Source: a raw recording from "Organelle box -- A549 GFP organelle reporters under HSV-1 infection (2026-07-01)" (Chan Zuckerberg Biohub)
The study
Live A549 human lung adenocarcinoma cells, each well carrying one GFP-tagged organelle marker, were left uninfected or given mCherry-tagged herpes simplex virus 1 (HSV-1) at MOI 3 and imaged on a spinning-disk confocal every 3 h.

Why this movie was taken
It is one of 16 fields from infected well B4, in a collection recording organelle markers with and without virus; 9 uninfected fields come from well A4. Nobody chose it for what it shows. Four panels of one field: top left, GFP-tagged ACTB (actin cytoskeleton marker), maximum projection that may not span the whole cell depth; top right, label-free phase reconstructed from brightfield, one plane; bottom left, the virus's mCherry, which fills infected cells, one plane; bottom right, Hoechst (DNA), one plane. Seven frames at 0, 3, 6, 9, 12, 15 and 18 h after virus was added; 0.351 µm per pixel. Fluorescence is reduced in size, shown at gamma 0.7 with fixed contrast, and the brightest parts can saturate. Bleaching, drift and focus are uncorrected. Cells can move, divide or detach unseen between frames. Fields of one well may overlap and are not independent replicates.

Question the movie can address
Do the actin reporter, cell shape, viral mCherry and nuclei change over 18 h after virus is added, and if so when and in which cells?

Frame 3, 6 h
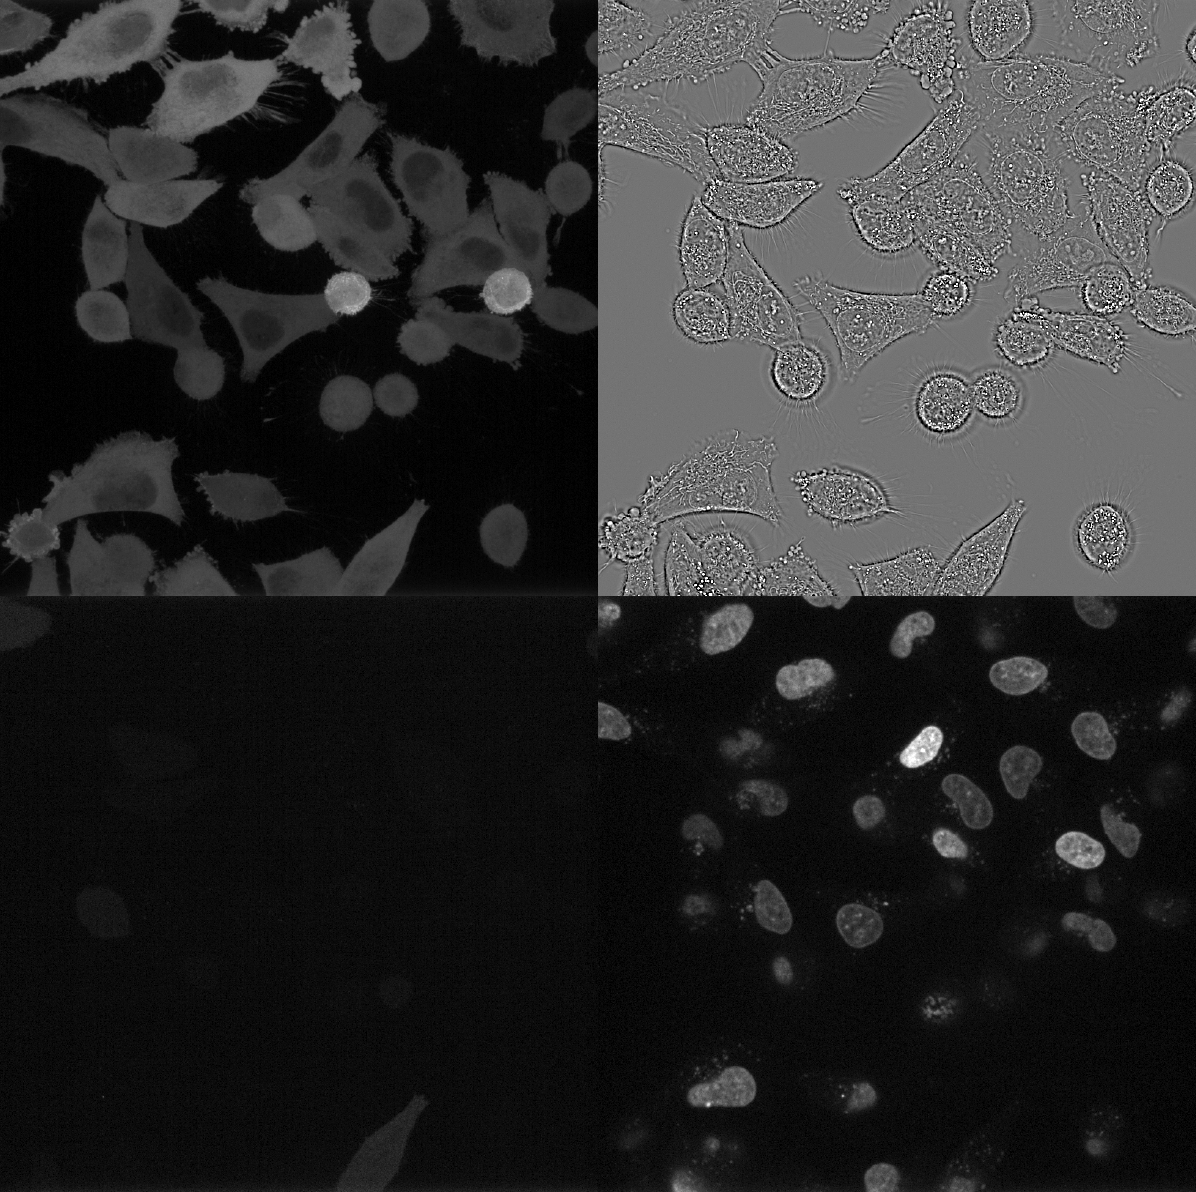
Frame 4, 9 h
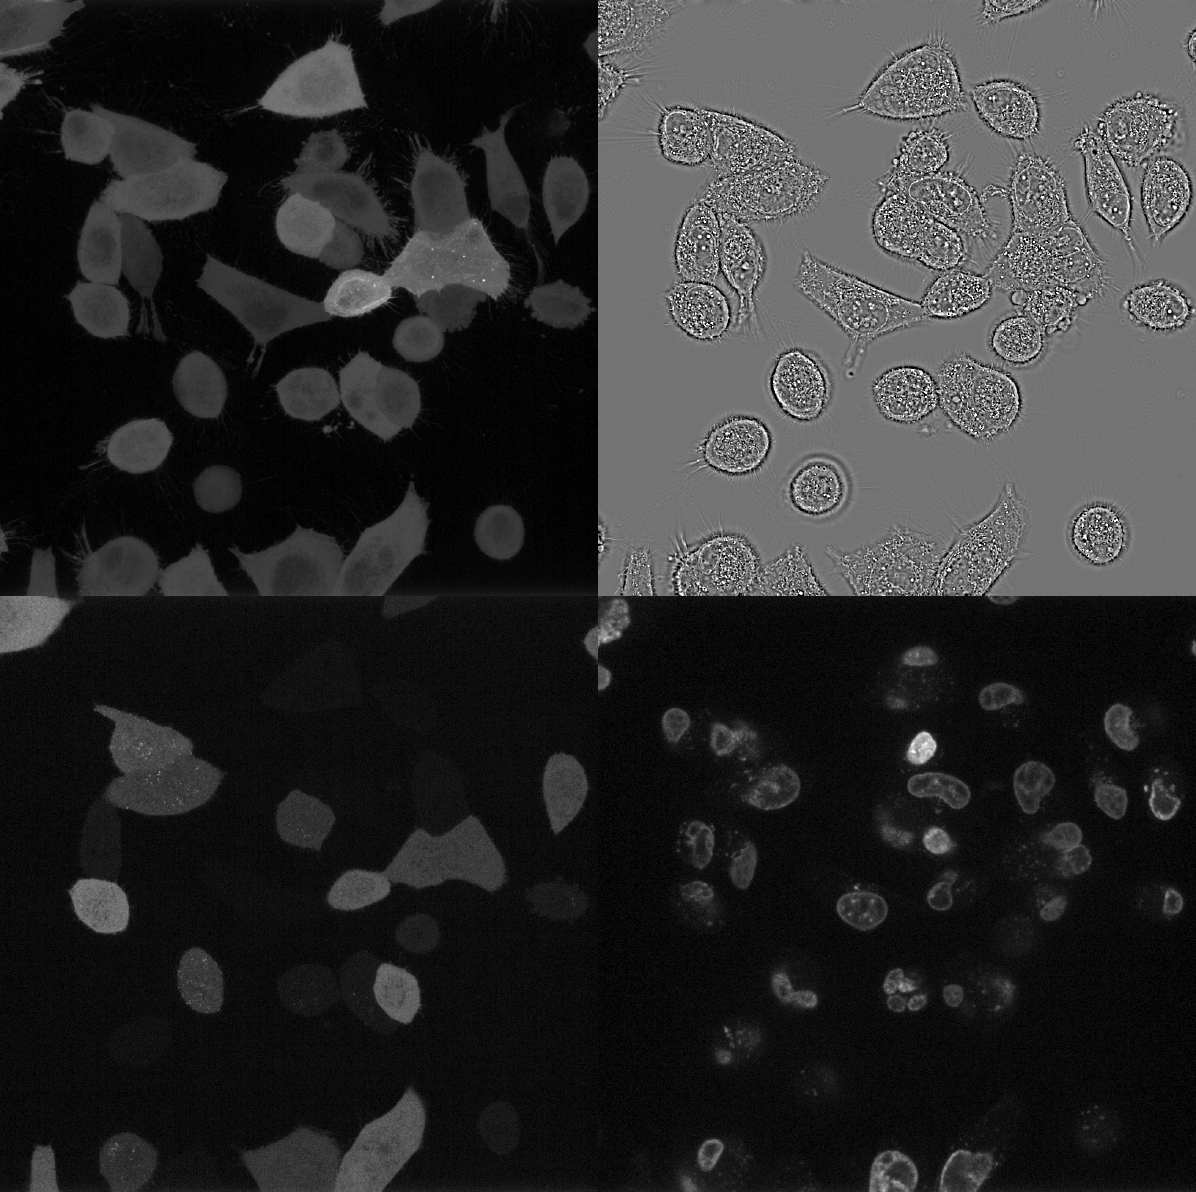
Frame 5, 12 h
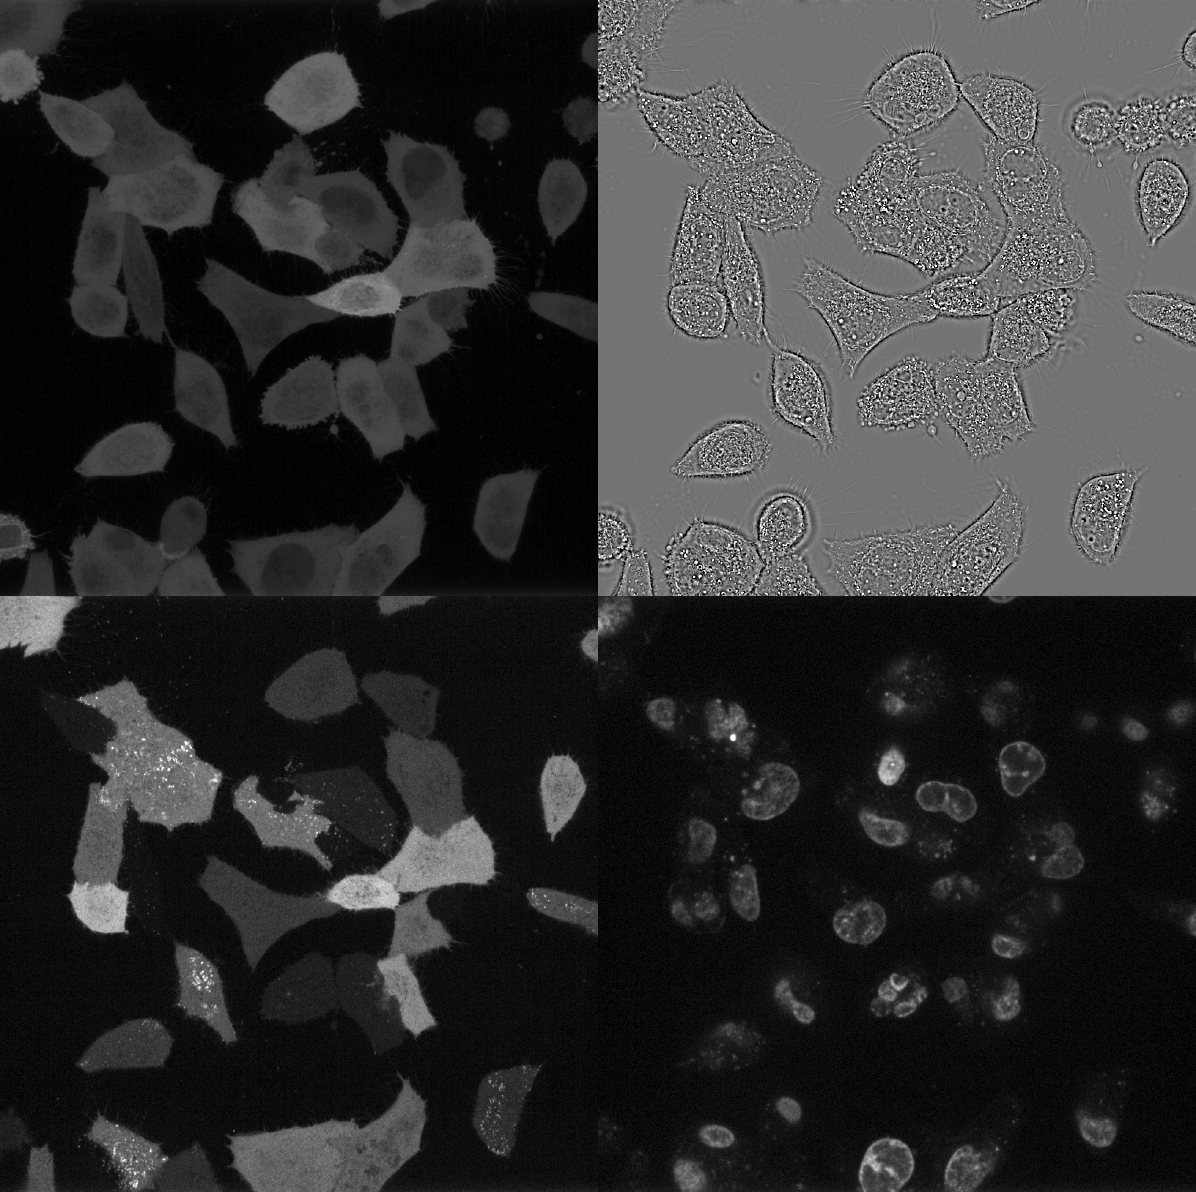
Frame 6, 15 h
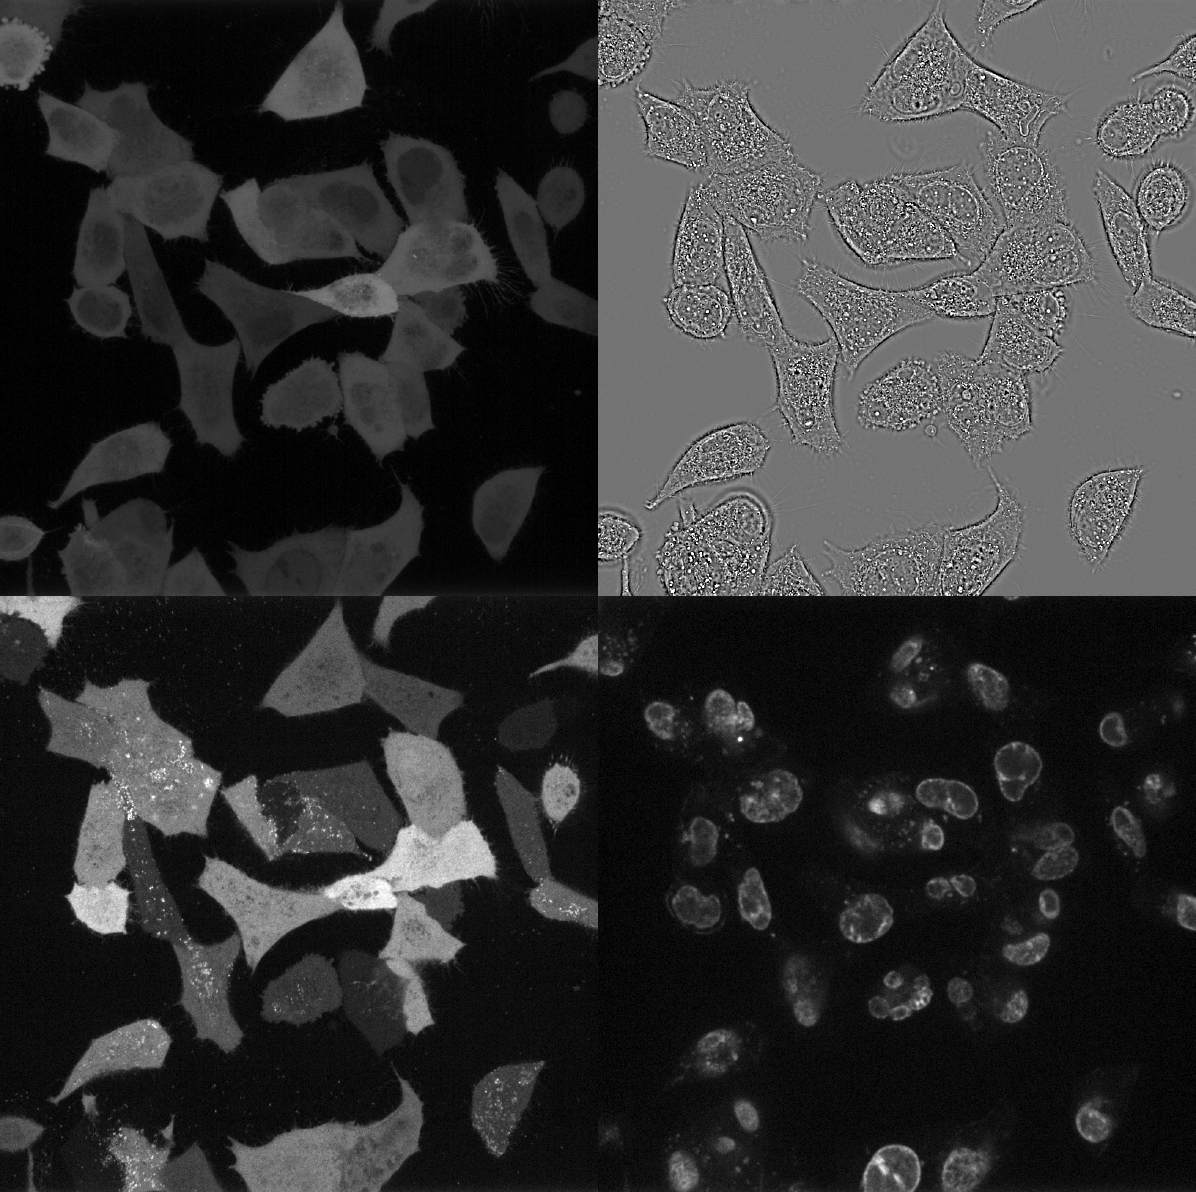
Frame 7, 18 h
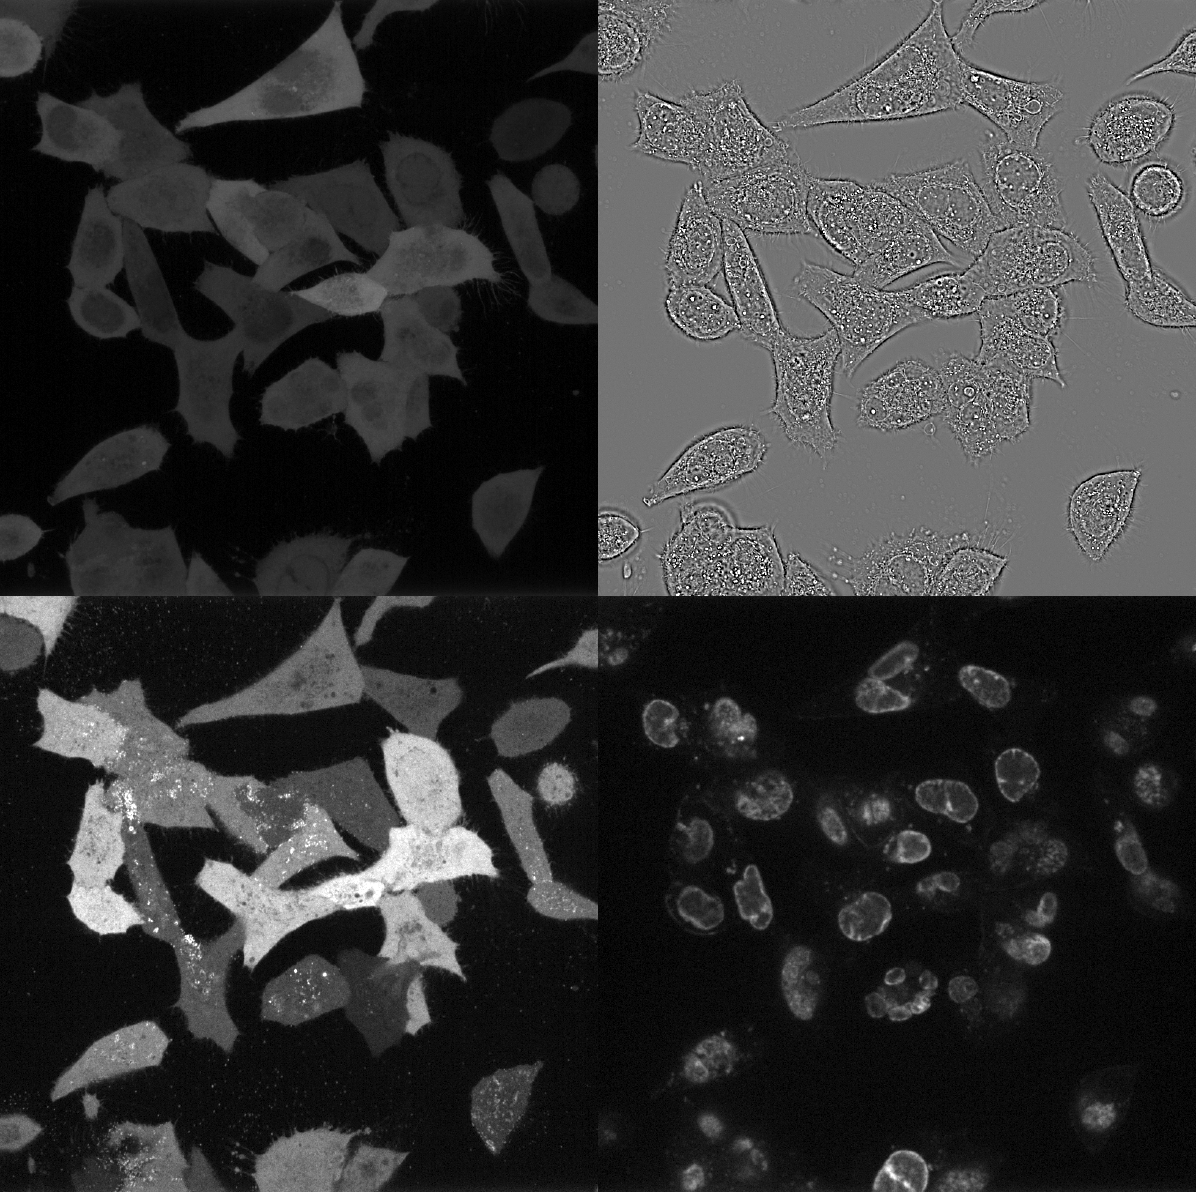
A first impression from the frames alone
Bright mCherry puncta appear in cells with little diffuse mCherry, concentrated beside brighter neighbours. Seen: the dim central cell has bright puncta along its ragged border with a brighter cell at 12 h, and the elongated cell at 15 h has puncta over weak diffuse signal, clustered where it meets neighbours. If puncta came only from a cell's own cytosolic mCherry, dim cells should tend to have dim puncta. Inference: some puncta may be taken from neighbours by endocytosis, trogocytosis or contact-directed virus and vesicle traffic, perhaps before the recipient's own expression rises. Overlapping cells in the single mCherry plane, or lysosomes concentrating acid-resistant mCherry, are alternatives.

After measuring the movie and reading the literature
Red specks in herpes-infected cells, unrelated to neighbours
Bright red specks do appear in weakly red herpes-infected cells from about 9-12 h, but 3 of 4 dim cells that touched no other cell had them too, and across 42 measurements they did not gather beside brighter neighbours, so the movies give no support for the idea that they were taken from those neighbours.

Infected A549 cells switch on the viral mCherry at different times, so dim and bright cells lie side by side. The first reader saw bright specks in dim cells, thought they gathered beside bright neighbours, and suggested some were taken from them.

The specks are real. They are essentially absent until 6 h and then multiply in the main field (67, 443, 704, 884 at 9-18 h), while two uninfected fields stay at 0-2. All three other infected fields opened, from the same well, show them. Both named cells carry them over weak diffuse mCherry, and among dim cells speck brightness is nearly unrelated to diffuse level.

The spatial claim fails. In 42 cell-frames with a brighter neighbour, specks lie no closer to it than the cell's own area does (mean percentile 0.489, p=0.57). Including almost the whole junction gives 0.498 in 48 cell-frames. The same test found every simulated bias. One cell-frame of 42 was enriched beside its neighbour, where the two cells overlap. Of dim cells touching no other cell in GFP, 3 of 4 had at least five specks, as did 21 of 46 cell-frames with a brighter neighbour. One such cell, at least 11 µm from any other, went from no specks at 9 h to 36 at 12 h. That is what the reader said would refute the idea, though isolated cells are few. The ragged border in the central cluster has a simpler cause: GFP shows stacked cells there, and mCherry is a single plane.

Where the specks come from is untested. My best guess is the cell's own reporter concentrated in a compartment: in the elongated cell they brighten as its diffuse mCherry rises, and red fluorescent proteins are known to resist digestion and collect in lysosomes (PMC9385206). Against it, specks did not coincide with Hoechst or phase granules and were as dense over nuclei as elsewhere, and in one field two cells had a few before any measurable diffuse mCherry. Contact-free uptake or surface binding of released particles therefore stays open; the main field does gather red specks on bare glass, but the other fields hardly do.

Transfer of HSV-1 particles to a neighbour before it expresses has already been filmed with tagged virions (PMC10883806). What is added here is only a lack of contact bias, in four fields of one well. The record has no paper and mentions no specks.

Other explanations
1. Overlap of cells in the single plane: about 85% for the ragged border, not for scattered puncta. For: GFP shows a bright cell stacked with two or three others there at 9-18 h. Against as a full account: isolated cells with puncta.
2. Uptake from touching bright neighbours (reader's reading): about 7% as main source. For: one enriched cell-frame of 42; visible junction clusters. Against: no pooled proximity bias, even at 1 px from the border, with power shown; isolated cells have puncta. Past contact between frames, and inward transport after uptake, could blur a bias.
3. Uptake or surface binding of released particles without contact: about 22%. For: main field has mCherry specks on cell-free glass, 0, 0.23, 1.21, 2.05 per 1000 px at 9, 12, 15, 18 h; puncta over nuclei; puncta before diffuse signal in B_4_7; brightness unrelated to diffuse level. Against: other three fields have 0-0.08 specks per 1000 px on glass yet about 2-8 in dim cells at 12-18 h.
4. Virions or assembly sites carrying a tagged structural protein: about 8%. The tag site is not given; the record says mCherry fills infected cells.
5. Autofluorescence, bleed-through or noise: under 3%; uninfected cells lack puncta.

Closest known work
PMC10883806 (passages opened), the nearest: HSV-1 with gM-pHluorin and mRFP-VP26; particles gather at cell-cell contacts, and in one Vero example a bolus passes at about 14 h to an uninfected cell that shows capsid protein about 4 h later. Same: red particles, contact, later expression in a recipient. Differs: tagged virions imaged every 60 s with transfer directly watched; here a cell-filling reporter, 3 h intervals, no contact bias. Left as new: only that reporter puncta in these A549 cells show no contact bias.
PMC9385206 (passages opened): red fluorescent protein resists lysosomal proteolysis and accumulates in lysosomes under basal conditions in mammalian cells. Same: red puncta without a GFP counterpart. Differs: LC3-fused mRFP, no virus, lysosomes identified.
PMC5671993 (abstract only): onset of HSV-1 gene expression varies by more than 3 h between cells, consistent with dim and bright cells side by side; its abstract does not mention puncta.
PMC5923088 (abstract opening only): microvesicles shed from HSV-1-infected oligodendroglial cells; different cells and assay.

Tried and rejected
Colocalisation of puncta with Hoechst, phase or GFP against points displaced 8-14 px: no consistent association; weak, because no positive control for lysosomes exists. 
Correlation of puncta amplitude with diffuse level (rho 0.75 and 0.64): rejected, the detection threshold rises with cell brightness; 0.18 on a common measure. 
Density v diffuse level flips sign with threshold, so it is not used. 
Isolated v contacted density in a check (4.8 v 1.4 per 1000 px, p=0.03): not claimed as a difference, since 5 cell-frames include one cell twice. The earlier list of isolated segments included cells that merely lack a red neighbour, so it was replaced by a GFP check. 
Glass specks do not thin out consistently away from bright cells. 
Could the data format make it? GFP is a maximum projection but mCherry is one plane, so overlap can fake ragged borders and a cell's puncta outside that plane are missed; gamma 0.7 was linearised for amplitudes; size reduction blurs small puncta; GFP and mCherry panels register within 0.3 px. None of these would create puncta in isolated infected cells and not in uninfected ones.

